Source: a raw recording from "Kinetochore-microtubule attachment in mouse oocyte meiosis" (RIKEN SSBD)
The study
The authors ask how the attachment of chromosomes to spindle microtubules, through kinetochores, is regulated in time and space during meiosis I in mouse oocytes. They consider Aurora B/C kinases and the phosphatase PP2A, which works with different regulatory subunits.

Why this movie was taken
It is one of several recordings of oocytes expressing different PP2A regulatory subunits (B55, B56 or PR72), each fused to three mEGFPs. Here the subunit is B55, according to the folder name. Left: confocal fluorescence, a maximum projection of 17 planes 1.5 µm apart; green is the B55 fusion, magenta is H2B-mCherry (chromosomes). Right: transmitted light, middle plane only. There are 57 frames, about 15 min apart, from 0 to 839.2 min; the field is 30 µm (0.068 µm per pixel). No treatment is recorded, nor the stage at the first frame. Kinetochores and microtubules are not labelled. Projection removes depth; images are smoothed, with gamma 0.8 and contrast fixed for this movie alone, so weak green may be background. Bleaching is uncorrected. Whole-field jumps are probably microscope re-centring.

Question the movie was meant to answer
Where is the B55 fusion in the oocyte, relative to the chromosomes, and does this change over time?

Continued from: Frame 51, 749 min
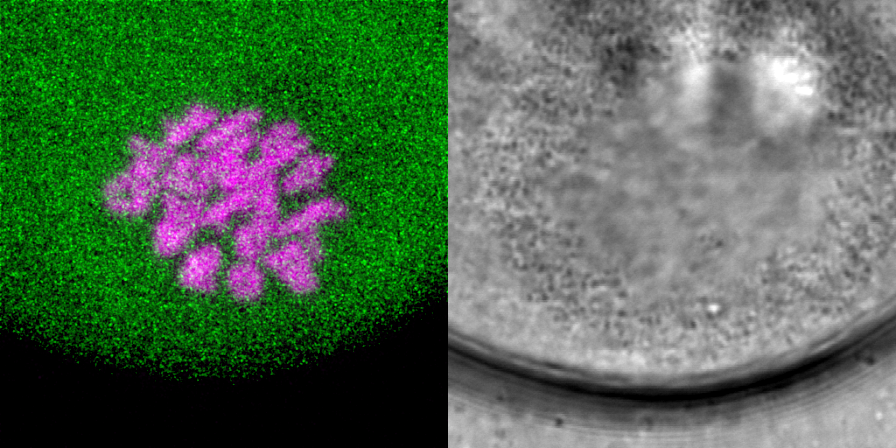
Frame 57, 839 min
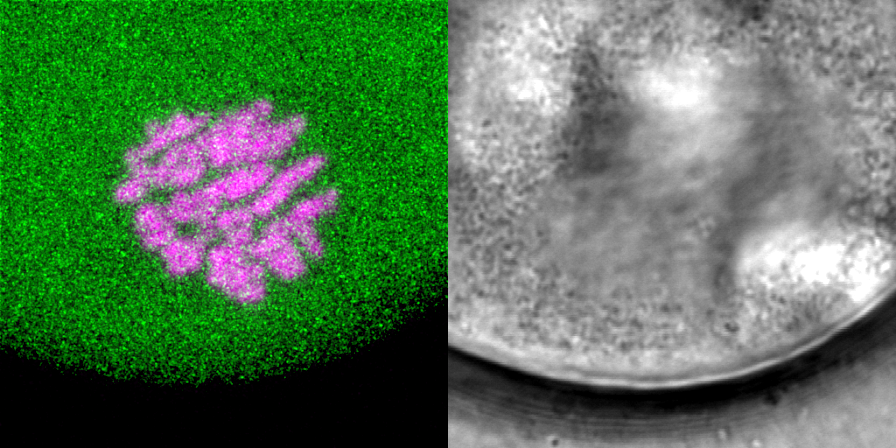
The oocyte ends the movie with its bivalents still joined, roughly 13 h after envelope breakdown. Two other oocytes expressing the same fusion under the same imaging entered anaphase I about 7 h after theirs, so this one is late, and neither light nor B55 overexpression is sufficient to hold every oocyte. An oocyte expressing PR72 also stayed unsegregated beyond 13 h. A prolonged checkpoint or poor health of this cell could explain the delay, but neither is tested here.

The bivalents become more uniformly oriented. The overlapping inner group resolves into nearly parallel rods by 779–794 min, while several near the cortex stay rounded; by 839 min fewer look round. This favours a shared bipolar pulling axis. The rods lean to a shallower angle and the array narrows briefly at 824 min, then both largely reverse, so spindle tilting is likelier than congression. A refractile region shifts gradually toward the cortex without carrying the array along, perhaps cytoplasmic flow or movement at another depth.

B55 stays diffuse in the cytoplasm and keeps brightening, as does H2B-mCherry, and the weak zone around the chromosomes is now indistinct, with no rims or paired spots. Apart from entering the nuclear space at breakdown, the fusion shows no convincing chromosomal or kinetochore recruitment, though a small pool could escape detection.

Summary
This mouse oocyte resumed meiosis I but did not separate its homologues. The B55 fusion stayed outside the intact germinal vesicle until 45 min. By 60 min the nuclear envelope had broken down and the fusion had filled the former nuclear space, briefly a little brighter there than farther out. Chromatin condensed into distinct bivalents by 90–150 min. These spread to about 22 µm, then repeatedly changed places as a prometaphase array; some left the group and rejoined it. Such movements fit kinetochores gaining and correcting microtubule attachments, a process that Aurora B/C and PP2A are thought to balance, though neither activity was measured.

Shared rod orientation from 240 min suggests bipolar pulling. The array tightened to about 15 by 13 µm by 495 min. At 569 min a band about 16 by 9 µm lay across a fibrous, granule-free spindle, suggesting alignment, but the band opened again by 599 min, probably through tilting. Later the array turned by about 70°, rocked back and leaned again near the cortex. At 839 min the bivalents were still joined, roughly 13 h after envelope breakdown.

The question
The movie answers partly. B55 is mainly cytoplasmic: excluded from the nucleus at 0–45 min and throughout the former nuclear space from 60 min. I saw no convincing chromosomal rims or paired kinetochore-like spots, and signal over the bivalents never exceeded that beside them. A weaker zone around the chromosomes began about 210 min, was deepest at about 420–510 min, and became indistinct by 839 min. It should not be read as a property of B55: two other oocytes with this fusion lacked it at similar times after breakdown, while one expressing PR72 had it. Dim fusion over autofluorescent organelles that surround the spindle could produce it.

Diffuse signal after breakdown agrees with antibody staining of B55α, but that work found it mainly in the nucleus before breakdown (PMC5432312), so the triple tag may cause the early exclusion. Projection, noise and the absence of a kinetochore marker leave a small pool possible. No clear paired spots stood out in one B56 oocyte during meiosis I either, so missing spots are weak evidence.

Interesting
1. The bivalents stay joined unusually long. Two other oocytes with the same fusion and imaging entered anaphase I about 7 h after breakdown, so these conditions alone do not impose the delay; a PR72 oocyte was delayed as well. The delay is clear, its cause unknown. Monitor securin and Mad2, inhibit Mps1, and compare delay with expression level across many oocytes.

2. The B55 fusion brightens late, while its weak zone fades. H2B-mCherry brightens too, so a depth change or accumulation of both expressed proteins is likelier than something specific to B55. I am confident of the brightening and unsure of its cause. Single-plane measurements with a spindle marker, an inert mEGFP fusion of similar size and uninjected oocytes, plus translation inhibition, would separate these and show how much is autofluorescence.

3. The bivalents form a band at 569 min that opens within 30 min. The spindle probably tilted, perhaps through actin-dependent forces or oocyte rolling: B55-channel signal over the chromosomes nearly doubled as the spindle came into the viewing plane. I am moderately confident of tilting over plate loss. Three-dimensional tracking of spindle poles, kinetochores and cortical landmarks, with and without actin disruption, would test this.

